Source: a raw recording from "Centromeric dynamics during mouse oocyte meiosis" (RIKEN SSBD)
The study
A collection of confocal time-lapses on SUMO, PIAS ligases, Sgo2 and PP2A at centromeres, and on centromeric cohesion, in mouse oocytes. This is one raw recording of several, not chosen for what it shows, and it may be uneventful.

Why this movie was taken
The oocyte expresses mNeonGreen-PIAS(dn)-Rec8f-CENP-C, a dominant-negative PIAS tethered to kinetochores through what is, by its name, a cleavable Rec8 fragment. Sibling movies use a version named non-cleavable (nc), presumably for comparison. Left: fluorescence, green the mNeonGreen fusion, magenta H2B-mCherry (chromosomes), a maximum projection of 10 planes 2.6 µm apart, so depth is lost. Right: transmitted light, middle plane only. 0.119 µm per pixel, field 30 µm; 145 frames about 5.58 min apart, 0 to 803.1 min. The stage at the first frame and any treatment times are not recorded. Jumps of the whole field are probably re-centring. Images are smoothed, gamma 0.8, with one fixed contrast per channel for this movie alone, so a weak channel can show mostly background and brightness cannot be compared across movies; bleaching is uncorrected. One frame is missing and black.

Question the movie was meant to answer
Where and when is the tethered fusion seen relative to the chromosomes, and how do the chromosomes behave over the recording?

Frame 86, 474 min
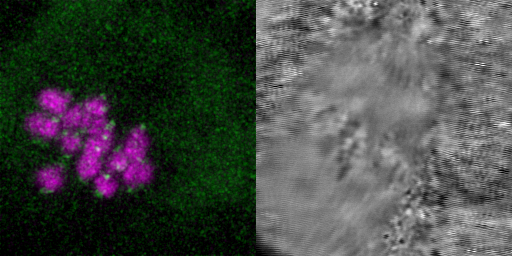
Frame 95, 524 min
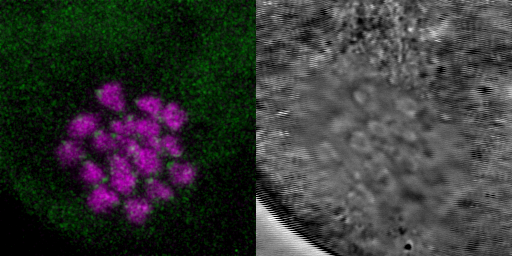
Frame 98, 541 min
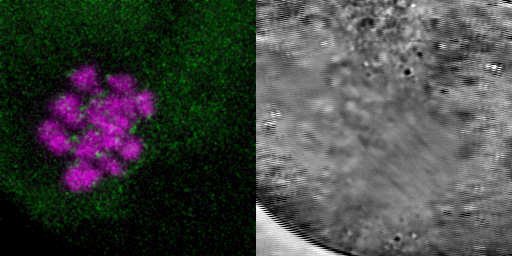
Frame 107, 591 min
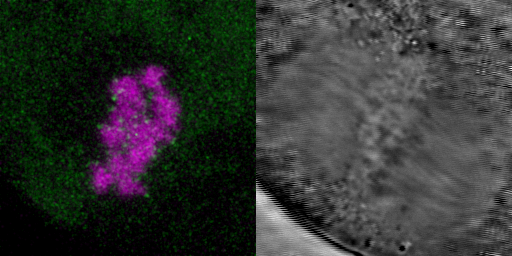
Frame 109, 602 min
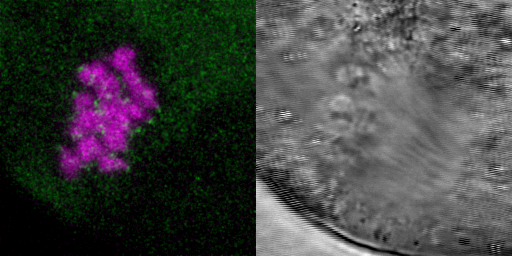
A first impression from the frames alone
One metaphase I plate is held for hours with no visible anaphase, although siblings with the same fusion divide. Seen: the nuclear envelope breaks down at 33-39 min, a near-complete plate is present by about 340-435 min, and one chromosome array with spindle fibres remains at 803 min. No two homologue sets part, even in near edge-on views at 591 and 630 min. Comparison: sibling movies, including three with this fusion, separate homologues about 6-9 h after breakdown. Inference: this cell is outside the range of its group, so the construct alone does not force the block. Candidates are a persistent checkpoint signal from repeatedly loosening bivalents, a higher dose of tethered PIAS(dn), weak APC/C activity, or light damage.

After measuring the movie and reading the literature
One egg cell never split its chromosomes
One of six recorded mouse egg cells kept its paired chromosomes together for nearly 13 hours after its nucleus opened, while the other five, carrying the same or a near-identical added protein, divided after about 6 to 9 hours; some control egg cells in other studies also fail to divide, so the cause here is unknown.

The tests that would reveal the cause could not be run: no uninjected control, checkpoint or APC/C marker, late Mps1 inhibition or comparable fusion dose is available. What follows establishes what happened, not why.

Mouse oocytes normally hold paired homologous chromosomes on a first meiotic spindle for several hours, then pull them apart and push one set into a polar body. One of the six oocytes viewed did not. Its nucleus broke down between 33 and 39 min, its bivalents gathered by about 300-340 min, and at 803 min, at least 12.7 h after breakdown, they were still together. The other five, three with the cleavable fusion and two with the non-cleavable one, separated homologues after about 6.0-8.8 h.

All 68 frames from 78 on show one array; only frame 88 is missing, with the same cluster on either side. In siblings, chromosome area drops to 0.51-0.63 across division; the lowest matching value here is 0.75. H2B signal is a weaker witness: on a wider window this cell's lowest step (0.80) meets the weakest sibling's (0.79), and its signal doubles late. Area also shrinks slowly during frames 95-114, as the spindle turns edge-on, and body counts in tilted late frames are low (11-12). Direct viewing and the absence of any abrupt fall decide the matter. Projection hides depth and could mask a separation along the viewing axis for a while, but the spindle was seen near edge-on again from about 590 min, so projection is unlikely to have produced the result; no averaging is involved, and the field edge is not touched.

The plate is not steadily held. Chromosomes stray at about 374 and 446-480 min, the spindle faces the viewer near 490-540 min, and a compact array then lasts about 200 min. The strays favour a checkpoint signal early; the late compact phase does not. Bivalents are slightly shorter than in three siblings by one measure and within range by the other.

The fusion alone did not force a block in five of five siblings. The simplest account is ordinary variation: in the nearest paper opened, 84% of control-injected oocytes divided (PMC3898714). At that rate one or more failures among six has a probability of about 0.65, an inference that borrows another laboratory's rate. Damage can look the same, and a high fusion dose remains possible; neither has positive evidence.

The source paper was not available. As it stands this is a single known kind of event. Time to anaphase against fusion level in all oocytes, with uninjected controls, would show whether it is more.

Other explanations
These are trigger-level alternatives; a checkpoint could be the route of any of them.
1. Checkpoint kept on by poorly attached bivalents, about 15%. For: chromosomes off the plate at about 374 and 446-480 min; plate slightly thinner than in three siblings (5.4 against 6.0-6.2 µm), as weak stretch would give. Against: no outlier from about 590 to 803 min and still no anaphase; kinetochore separation lies within sibling range; several misaligned bivalents are reported not to delay meiosis I (PMC5665484).
2. DNA or light damage, about 12%. For: damage arrests mouse oocytes in meiosis I through the checkpoint without loss of stretch or attachment (PMC4659839, PMC5665484). Against: five siblings with similar frame intervals divided; actual light dose is not recorded and no damage marker exists.
3. Higher fusion dose or another construct effect in this cell, about 11%. For: absolute dose cannot be compared because contrast is set per movie. Against: both fusion versions allow division (5 of 5); kinetochore green falls over metaphase in all six, without an obvious outlier, but this display-scaled curve cannot rank dose.
4. Missed anaphase (black frame, field, depth), about 2%: one array in every frame, no edge contact, no abrupt fall in area.

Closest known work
Nearest opened: PMC3898714: 84% of control-injected oocytes extrude a polar body, n = 63. Same: a minority of control oocytes fails meiosis I. Differs: other construct and strain; the passage does not say how the failures look. Left as new: only this single cell, no new principle.
PMC2082075 (opened): control polar bodies 7.5-9.5 h after breakdown; this cell is far outside.
PMC8629431 (opened): experimentally handled oocytes, including fused ones, divide in 76-86% of cases at about 536-563 min; no SUMO construct.
PMC4659839 and PMC5665484 (opened): damage gives checkpoint-dependent meiosis I arrest with normal stretch; cause untested here.
PMC5222697 (search abstract only): PIAS/SUMO in C. elegans oocyte congression; holocentric chromosomes.
PMC4616058 (search abstract only): silencing the deSUMOylase SENP3 impairs mouse polar body extrusion; opposite enzyme.

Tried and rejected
Missed anaphase: rejected on all 68 displayed frames and on area; H2B sum alone is weaker. Body counts: not decisive, since tilted late frames of main (12, 11) resemble L38 after division (9-11). Two-cluster dip score: failed its controls, as the intact main plate scored up to 0.64 and separated L38 frame 102 only 0.45. Reduced stretch: small, mixed in sign between measures, and tilt-dependent. Dose comparison: not valid with per-movie contrast.

